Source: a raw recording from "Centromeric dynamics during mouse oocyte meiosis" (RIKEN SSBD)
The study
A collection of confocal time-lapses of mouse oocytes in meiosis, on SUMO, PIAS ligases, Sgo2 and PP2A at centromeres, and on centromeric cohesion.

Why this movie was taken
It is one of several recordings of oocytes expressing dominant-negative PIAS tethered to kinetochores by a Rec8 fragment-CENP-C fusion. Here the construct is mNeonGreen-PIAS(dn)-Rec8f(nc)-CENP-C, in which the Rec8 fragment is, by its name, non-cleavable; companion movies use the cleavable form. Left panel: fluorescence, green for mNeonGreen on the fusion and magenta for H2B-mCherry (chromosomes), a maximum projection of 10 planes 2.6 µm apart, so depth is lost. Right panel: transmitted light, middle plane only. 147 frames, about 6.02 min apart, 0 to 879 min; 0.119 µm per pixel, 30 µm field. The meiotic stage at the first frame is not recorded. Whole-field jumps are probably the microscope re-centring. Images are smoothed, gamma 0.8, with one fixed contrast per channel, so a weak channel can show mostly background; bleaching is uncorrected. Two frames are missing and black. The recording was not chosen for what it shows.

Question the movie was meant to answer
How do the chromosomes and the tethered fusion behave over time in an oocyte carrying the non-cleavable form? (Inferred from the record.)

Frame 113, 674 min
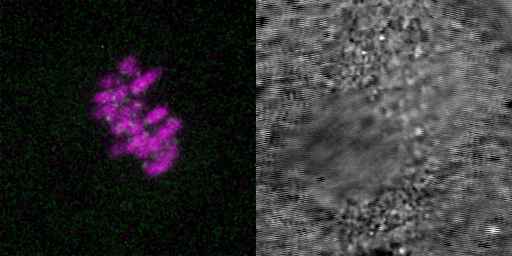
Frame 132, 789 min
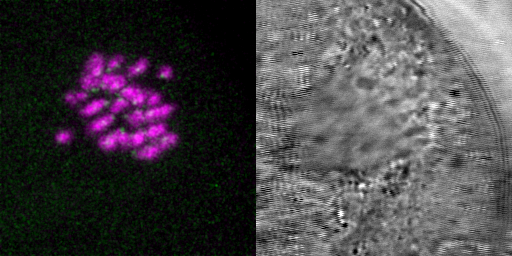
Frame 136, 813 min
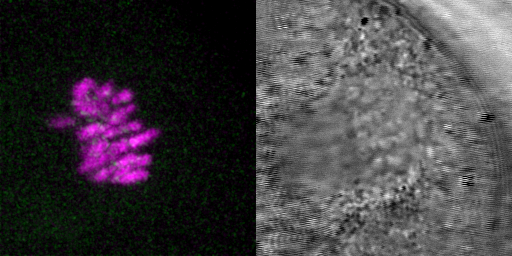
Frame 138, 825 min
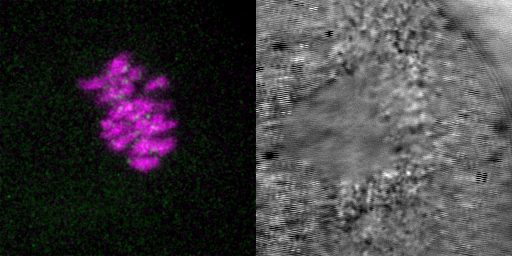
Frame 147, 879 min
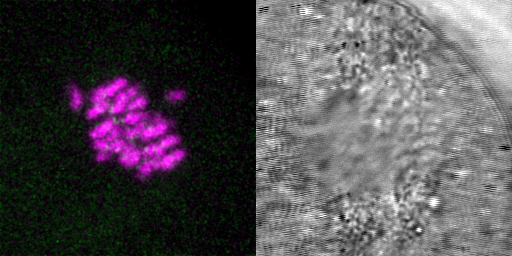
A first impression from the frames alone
Chromatid-sized bodies repeatedly leave the metaphase II array. Seen: at 789-801 min small H2B bodies stand off opposite sides of the array, with a dim rod as a third at 801 min, and two stand off again at 879 min. Earlier notes put three of them at about one-fortieth of total H2B each, one sister chromatid's share. At 801 min the cortical-side stray carries a single fusion focus facing the plate. Known: a lone chromatid cannot bi-orient and tends to oscillate off the plate. Inference: centromeric cohesion may be weakened where dominant-negative PIAS is tethered, despite the non-cleavable linker. Small dyads with unstable attachments, or depth undersampling at 2.6 µm steps, remain open. Two of three cleavable companions also had strays, so any effect may belong to the fusion or to imaging and not to the linker.

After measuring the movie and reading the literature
Small chromosome bodies wander from egg's chromosome plate
In a mouse egg with a blocked SUMO enzyme tethered at its centromeres, two or three small chromosome bodies leave the lined-up chromosomes and return; they may be sister copies that came apart too early, as already reported when this pathway is blocked, but the images cannot prove that they are not small whole chromosomes.

The decisive tests, counting centromeres on each stray and comparing with uninjected or active-PIAS oocytes, cannot be run on this dataset. What follows is therefore an estimate.

A mouse egg in metaphase II holds twenty chromosomes, each of two sisters joined at the centromere. A lone sister cannot be pulled from both poles and tends to drift. The first reader suspected lone sisters here, in one oocyte carrying tethered dominant-negative PIAS.

The strays are real. Between 777 and 807 min at least two bodies stand off the plate in 6 of 6 frames, 5.6-7.2 µm on the cortical side and 7-8.5 µm opposite, with a third rod at 801 min. By 819 min they have returned; bodies leave again at 867-879 min. Earlier excursions, some during normal congression, bring the count to 37 of 67 frames.

Their identity is less secure. At 789-801 min two or more strays each carry 2.7% or less of visible H2B, in 3 of 4 frames from 783 min. A companion, L52, resolves into exactly twenty bodies in nine frames, and its second smallest body is never that small (0 of 9). This favours single chromatids. But the absolute signal of the late strays equals that of an earlier, apparently dyad-sized body; it is the visible total that rose from about 1,850 to 3,400. The main plate is side-on and L52 face-on, so a dyad seen end-on could look half-size. A maximum projection with 2.6 µm steps could thus have produced the size result, though not the movement. I put single chromatids at 0.6 and small dyads alone at 0.35.

Similar strays are clear in 3 of 5 other oocytes, two non-cleavable and one cleavable, ambiguous in one, and nearly absent in cleavable L52. The linker therefore cannot be given the effect, and the cause remains untested. 'Despite the non-cleavable linker' also seems to me reversed: the linker joins PIAS(dn), not the sisters, and a non-cleavable form should hold the inhibitor at the centromere after anaphase I (inference).

Nothing here needs a new explanation. The likely source, Ding et al. 2018, was not readable, but its title and a citing paper (PMC12436617) state that PIAS and SUMO maintain centromeric cohesion after anaphase I. The nearest paper that I opened, PMC9858517, shows single chromatids dispersing and realigning in mouse eggs with reduced Rec8. What remains as new is at most the same behaviour in this construct, and the source may already show it.

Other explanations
1) Small dyads with unstable attachments: about 0.35 for all late strays. For: equal absolute H2B early and late; a two-lobed, 3.6-4.2% body in the same oocyte; chromosomes reach 15 µm from the centre in normal prometaphase II (PMC6680117). Against: two or three at 2.7% or less together; they persist hours after congression, which took about 70 min in that paper.
2) Projection geometry: a dyad seen end-on beside side-on neighbours would show about half its share. It can explain the round stray at 131-134 (2.2 x 2.1 µm), and with depth undersampling could produce the size result. It is a main route to rival 1. Against: the same body becomes a 3.2 x 1.8 µm rod at 135 without gaining share (2.7%). It cannot explain the movement.
3) Expression, culture or light: not separable here. L52, same day, stays ordered, so imaging alone is insufficient in that one oocyte.
4) Linker-specific effect: not supported. Strays in 3 of 4 non-cleavable oocytes including main (the fourth ambiguous) and 1 of 2 cleavable ones.
5) Splicing, drift or display artefact: contradicted by continuous paths and fixed contrast.

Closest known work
Nearest opened: PMC9858517 (passages read). Mouse MII eggs with partial Rec8 degradation: single chromatids separate, disperse and often realign. Same behaviour and live H2B readout; differs in cause (Rec8 degradation, actin) and in 3D tracking and centromere counts. What is left as new: only that similar bodies appear in PIAS(dn)-tethered oocytes, which is expected from Ding 2018 and may be in it.
PMC12618256 (passages read): REC8 degradation gives up to four single chromatids in 1.5 h; different cause.
PMC12436617 (passages read): cites Ding 2018 for PIAS/SUMO after anaphase I; single sisters when separase stays active.
PMC6680117 (passages read): normal prometaphase II; benchmark for the dyad rival.
PMC8013787, PMC8629431 (passages read): deprotection of centromeric cohesin; background.
PMC5454377 (abstract only): age-related premature sister separation through low securin.

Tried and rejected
Anaphase I (frame 64) as dyad standard: merged into 17 pieces, 1.7-9.1%. Counting bodies in the main plate, 21-25 in frames 130-134: depends on overlap and splitting. My first standard, 3 frames of L52 with no body below 2.7%: extended to 9 frames, where the minimum is 2.5%, so the earlier limit was slightly too strict. My first reading that strays shrank from dyad to chromatid size with time: withdrawn, because absolute H2B is unchanged. Foci per stray: near noise. Linker comparison by stray frequency: too few and unequal movies. Finding Ding 2018 in the open search: failed.

